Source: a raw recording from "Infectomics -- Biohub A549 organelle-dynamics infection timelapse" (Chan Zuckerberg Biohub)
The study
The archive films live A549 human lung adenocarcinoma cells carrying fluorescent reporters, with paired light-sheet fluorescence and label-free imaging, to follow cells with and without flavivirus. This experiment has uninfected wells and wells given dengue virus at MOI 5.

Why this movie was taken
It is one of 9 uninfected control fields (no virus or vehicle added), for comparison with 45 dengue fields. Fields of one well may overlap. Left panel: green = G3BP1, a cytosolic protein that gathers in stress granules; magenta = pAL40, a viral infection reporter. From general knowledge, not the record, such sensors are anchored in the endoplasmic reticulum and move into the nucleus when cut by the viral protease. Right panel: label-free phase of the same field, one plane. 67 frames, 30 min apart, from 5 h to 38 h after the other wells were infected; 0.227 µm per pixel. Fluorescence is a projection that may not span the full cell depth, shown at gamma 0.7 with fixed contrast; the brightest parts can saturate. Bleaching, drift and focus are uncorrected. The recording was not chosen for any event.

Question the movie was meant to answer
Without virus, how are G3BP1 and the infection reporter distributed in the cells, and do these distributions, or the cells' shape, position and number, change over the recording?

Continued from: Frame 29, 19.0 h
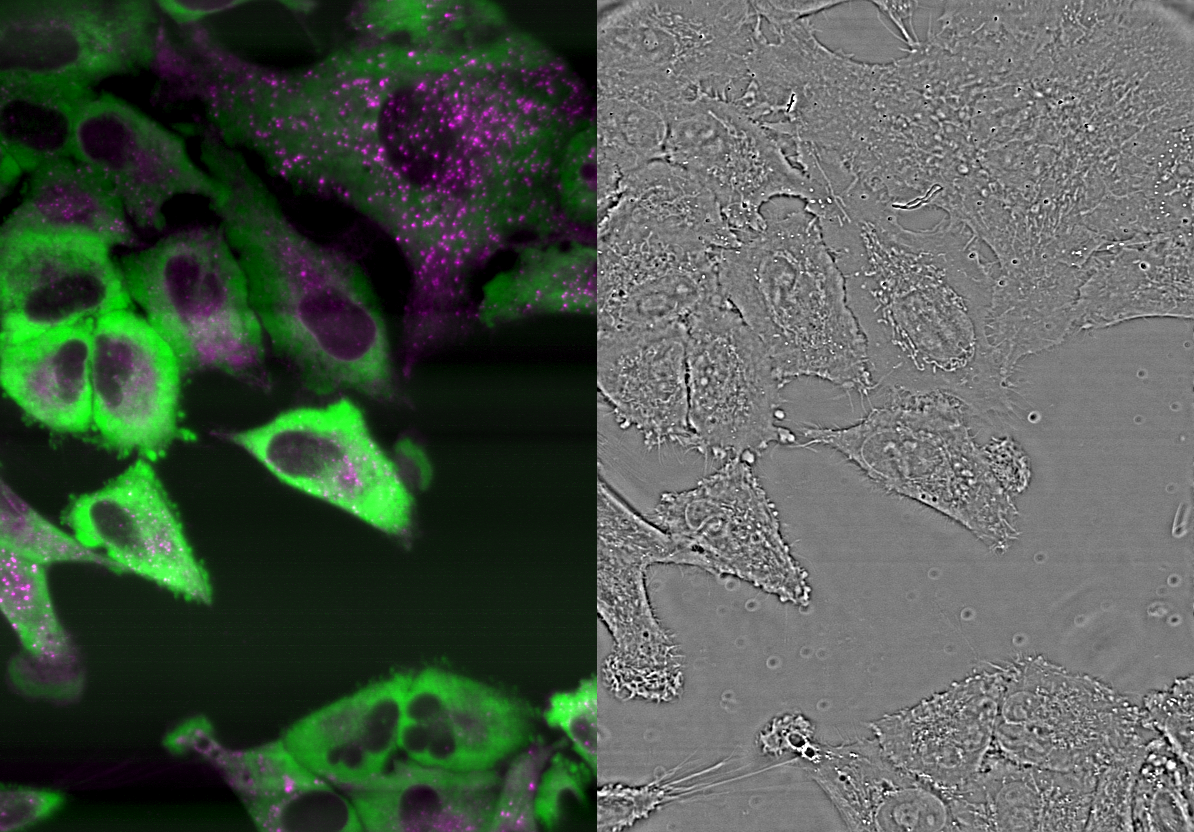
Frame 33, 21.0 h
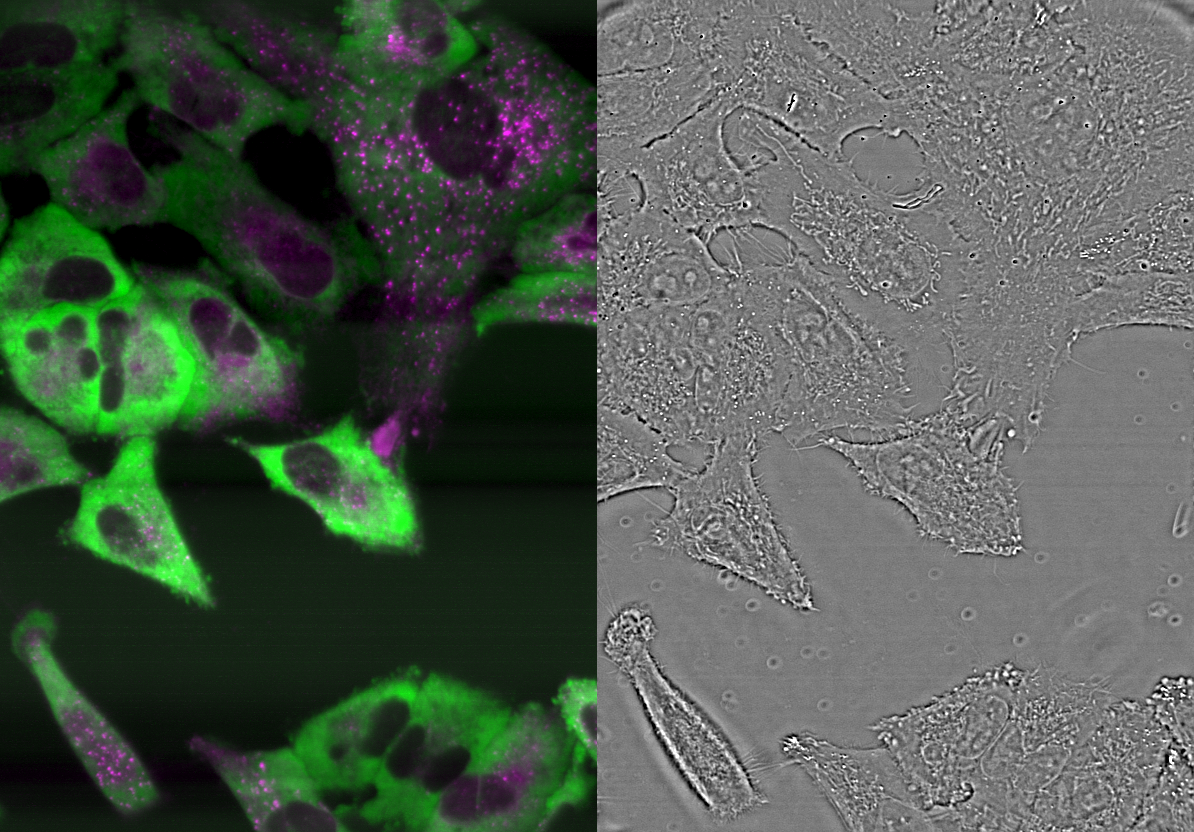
The recently divided island cells are returning to interphase with abnormal nuclei. By 19.5 h the nuclei of both daughters look lobed, and by 21.0 h one daughter holds several separate G3BP1-free compartments while the other's nucleus forms a lobed bar along their shared border. Uneven chromosome segregation, with nuclear envelopes re-forming around separated chromosome groups, would explain this, as in the lower-group daughters. Both flatten and lose their blebs by 21.0 h.

The top cell drives a pAL40-rich protrusion into the gap, and its bright tip reaches the bright cell at the island's lower margin by 21.0 h. That cell ruffles on its opposite side at 20.5 h and then spreads there, again consistent with contact inhibition. The pAL40-rich crawler at the left breaks free, heads toward the lower group, then shows a ruffled tip at its former rear by 21.0 h, suggesting polarity reversal.

G3BP1 forms no convincing granules. Thin pAL40 rims outline the new nuclear lobes, and some nuclei show pAL40 haze, partly accentuated by G3BP1 exclusion, without clear sustained gain.

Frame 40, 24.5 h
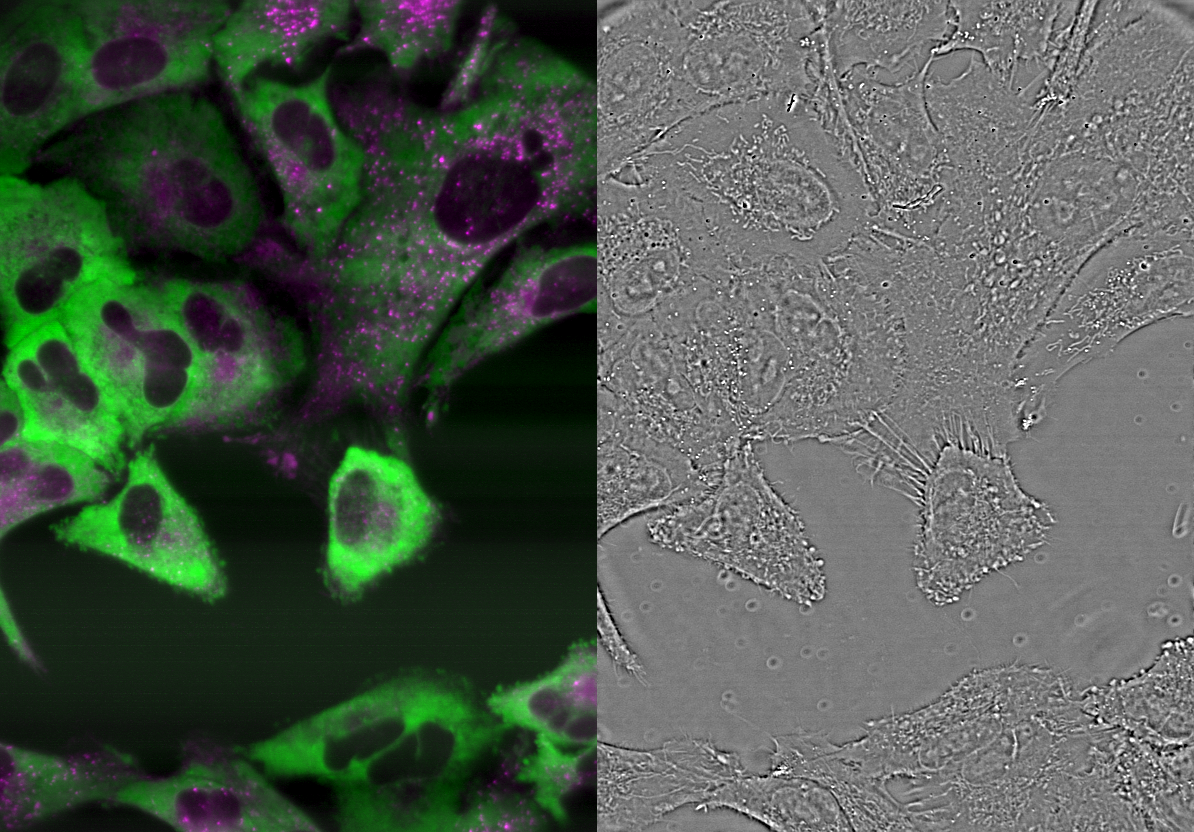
The divided island cells settle into interphase without regaining single smooth nuclei. One daughter's bar-shaped nucleus leaves the shared border and by 24.5 h is a dumbbell, with pAL40 haze in its concavity. The other's separate compartments gather into a lobed cluster, though projection cannot show whether they join. Persistent lobing fits the earlier suspicion of faulty segregation.

The island closes most of its upper gaps by 23.0 h as neighbours spread, and a cell with a bilobed nucleus pushes in from the top. The bright lower-margin cell ruffles on its outer side at 24.0 h, then abruptly contracts by 24.5 h, leaving a fan of retraction fibres toward the island. Tension probably overcame its adhesions; early mitotic rounding remains possible.

A second cell meets the left crawler at 22.0 h. One then joins the lower group while a process withdraws leftward, so the crawler's reversal remains uncertain.

G3BP1 forms no convincing granules. pAL40 haze over one left-edge cell's nucleus reaches about twice the surrounding cytoplasm at 23.0 h but only about 1.2 times by 23.5 h, while its rim stays visible; overlap in a thick cell explains this better than lasting release.

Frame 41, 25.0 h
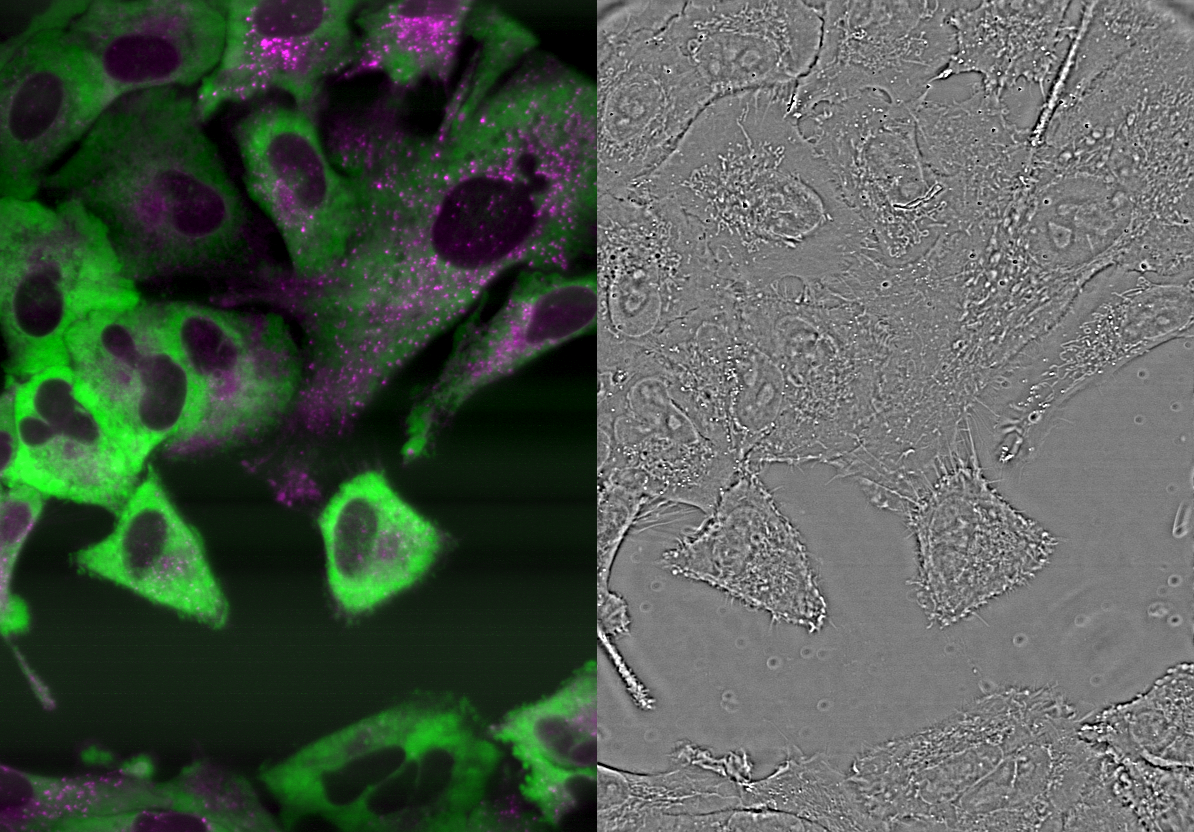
The contracted bright lower-margin cell has probably lost adhesion rather than entered mitosis. It stays compact at 25.0 h without rounding further, G3BP1 still outlines an intact nucleus, and its retraction-fibre fan is sparser, as if residual attachments were letting go. This weakens early mitotic rounding, though it doesn't exclude a later entry.

At the left edge, the cell carrying pAL40 haze pulls away from the island and narrows, leaving fibres across the new gap. Its lower process, or that of a cell it overlaps, becomes a G3BP1-filled bulge with a thin tail: either cytoplasm is draining from a retracting process, or it is flowing forward into a new front. The daughter with the lobed nuclear cluster spreads a broader lower margin beside this gap. In the lower group, the bilobed cell loses its pointed arm and a space opens between it and its neighbour. The whole field also shifts by about 6 µm, so small common displacements are not migration.

Both daughters keep lobed nuclei. G3BP1 forms no convincing granules, and the left-edge cell's nuclear haze persists without clearly increasing, so contraction and detachment trigger neither readout.

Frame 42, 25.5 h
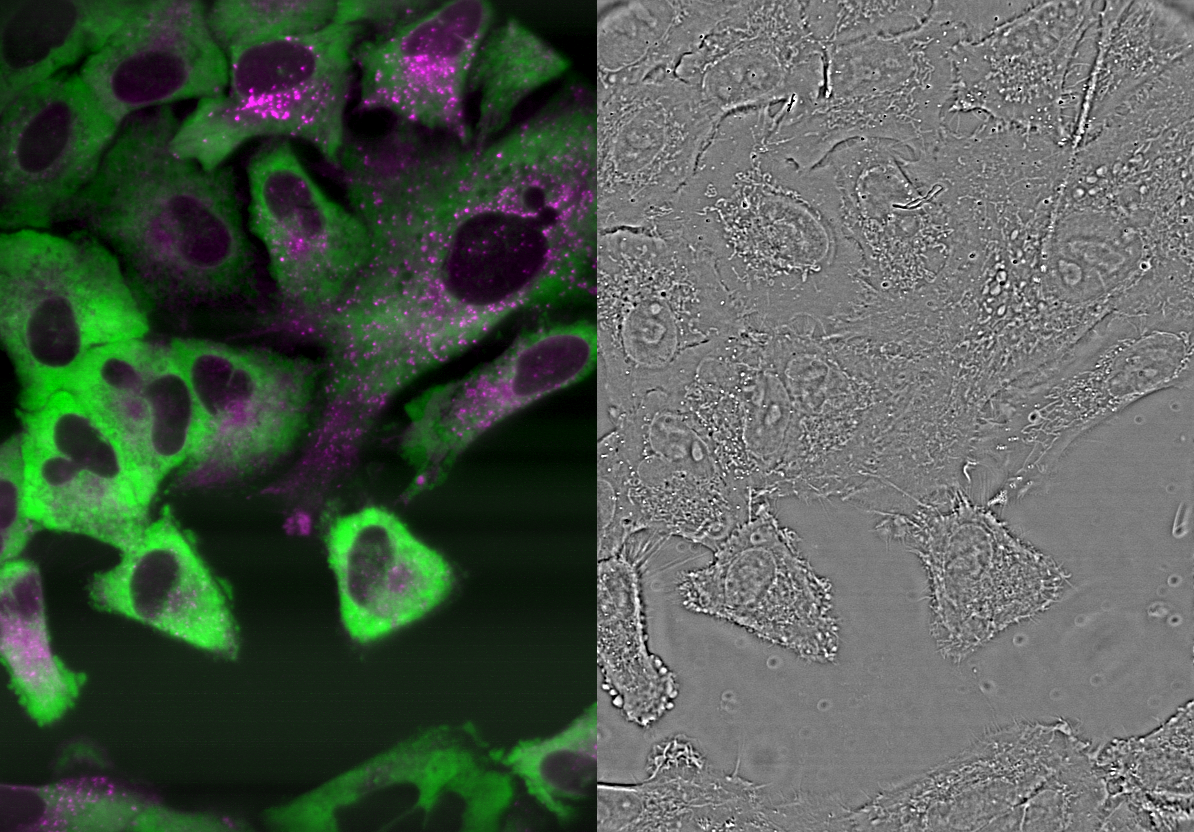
The left-edge cell turns its narrow lower process into a broad front and moves its body into the open space. The G3BP1-filled bulge widens into a blebby, ruffled margin, the thin tail disappears, and the nucleus advances by roughly 10 µm even after allowing for a whole-field drift of about 8 µm. Actomyosin contraction probably drove cytoplasm forward while the rear detached, leaving fibres toward the island. pAL40 now concentrates ahead of the nucleus, which appears darker than that cytoplasm, favouring overlap over reporter release.

At the right edge, another cell advances toward the gap and spreads a lamella behind its narrow tip. The top cell's outlying pAL40 cluster compacts, perhaps as its protrusion tip withdraws. The contracted bright cell stays compact with an intact nucleus, weakening early mitosis further.

G3BP1 forms no convincing granules, and the divided cells keep their lobed nuclei.

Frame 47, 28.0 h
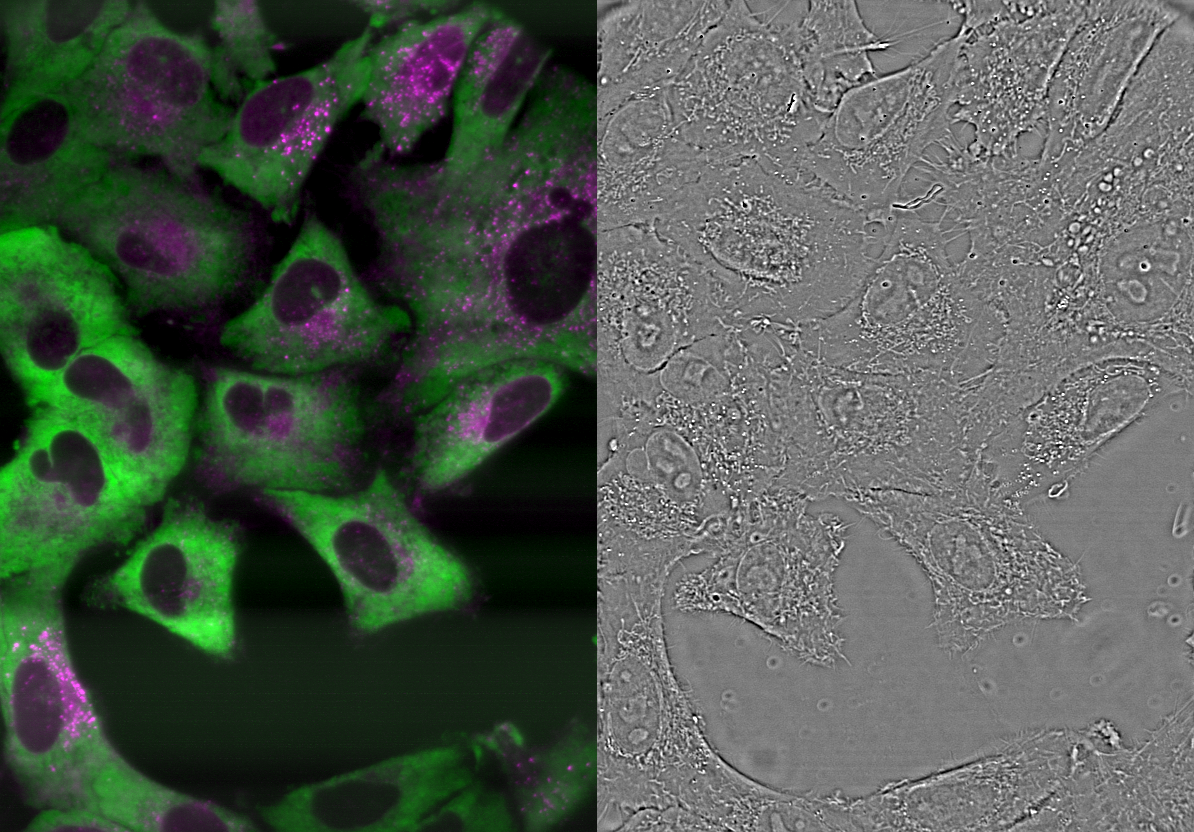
The contracted bright lower-margin cell recovers and re-spreads toward the island, so its collapse was a reversible loss of adhesion and not mitotic entry. It extends a point at 26.0 h, broadens it into a ruffled lamella by 26.5 h, and meets the island's lower edge by about 27.5 h, its nucleus intact throughout. The top cell's pAL40-lined protrusion withdraws between 26.0 and 27.0 h, which may have freed this path. The other bright cell, probably the former spindle-shaped crawler, ruffles left, upward, then toward the re-spreading cell at 27.5 h, but keeps none of these fronts, suggesting unstable polarity.

The left-edge cell reaches the lower group by about 26.5 h. A pAL40-rich cell then spreads behind it, and the smooth, concave free edge joining both groups suggests contractile tension.

The dumbbell nucleus, apparently split at 25.5 h, shows a continuous bridge at 26.0 h, favouring joined lobes over separate nuclei. The heart-shaped nucleus beside it cradles pAL40 haze in its cleft. G3BP1 forms no convincing granules, and pAL40 shows no sustained nuclear filling.

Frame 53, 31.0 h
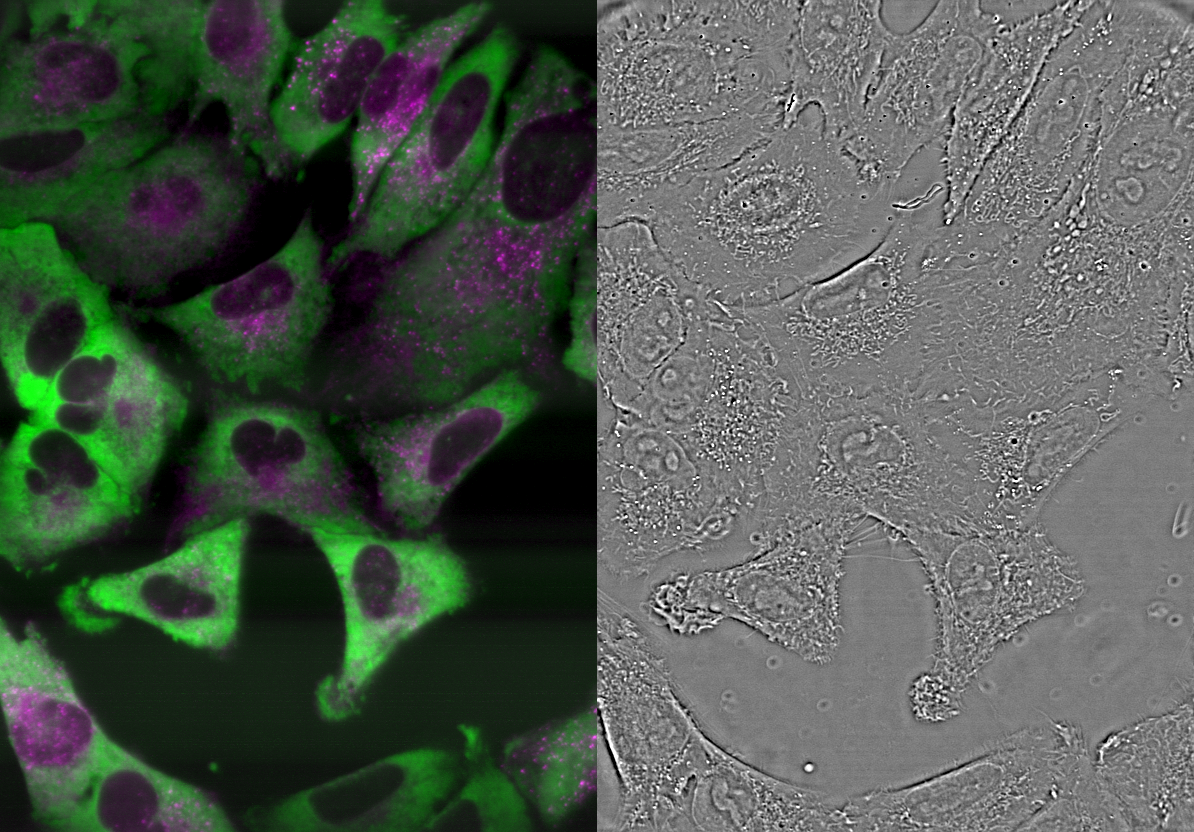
The two bright lower cells keep building and abandoning fronts. The left cell ruffles underneath at 28.5 h, then drives out a large, narrow-necked leftward lobe by 31.0 h. The right cell extends a ruffled foot by 30.0 h, partly withdraws it at 30.5 h and re-forms it by 31.0 h. Both stay anchored near the island's lower edge, and fibres span the arch between them, so their fronts probably pull against lasting adhesions.

The lower group separates from the island at the left edge by 31.0 h, breaking the formerly continuous free margin. Its puncta-rich cell moves out past the edge by about 30.5 h, and a neighbour with finer, hazier pAL40 takes its place. That neighbour already carries pAL40 across its nucleus at 29.5 h, so the change reflects cells exchanging places and overlap, not reporter moving into a nucleus.

The dumbbell nucleus broadens at 29.0 h, then shows deep clefts and almost separate lobes from 30.0 h. Rotation or folding of a lobed nucleus could explain this, so the earlier bridge does not settle its connectivity.

At the top, elongated cells pack side by side. I see no division, and G3BP1 forms no convincing granules.

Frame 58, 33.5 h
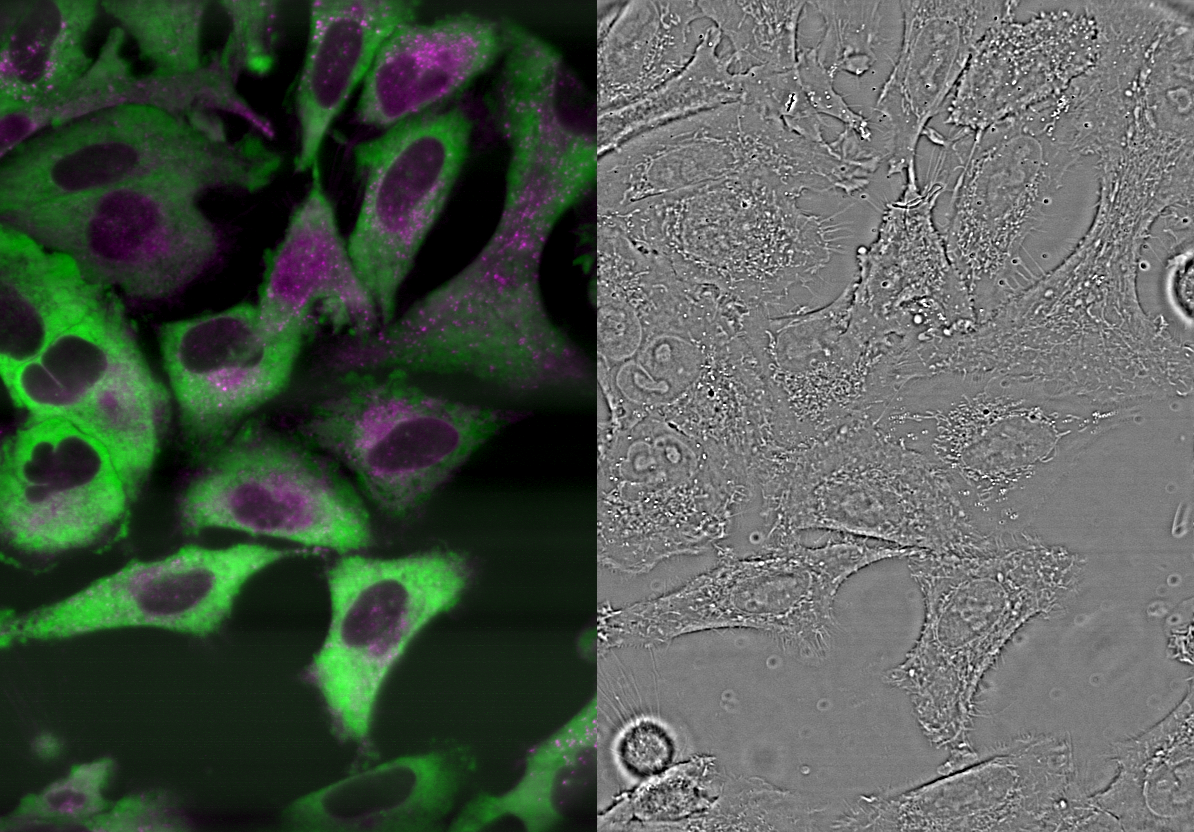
The lower group breaks apart and one of its cells probably divides. The pAL40-hazed cell narrows toward the left edge through 32.5 h, and by 33.0 h a rounded, oval cell lies there amid radiating retraction fibres, crossed by two parallel bands that look like separating chromosome sets. At 33.5 h two bodies lie side by side, one still round and one already flatter and granular, as expected of daughters re-spreading at different rates. I see no furrow, so detachment of a neighbour is not fully excluded; the round body's weak fluorescence may mean it rises beyond the projection. Another rounded cell appears at the right edge from 33.0 h.

A cell from the top crawls into the upper gap, contacts the island cell below by 32.5 h and ruffles at its front by 33.5 h, its rear stretched to a thin tether.

The left bright lower cell abandons its lobe by 31.5 h, then extends leftward past the field edge by 33.5 h. Its partner still builds and withdraws short fronts.

The central cell's cleft nucleus turns oval as pAL40 gathers over it, favouring rotation and overlap over release. G3BP1 forms no convincing granules.

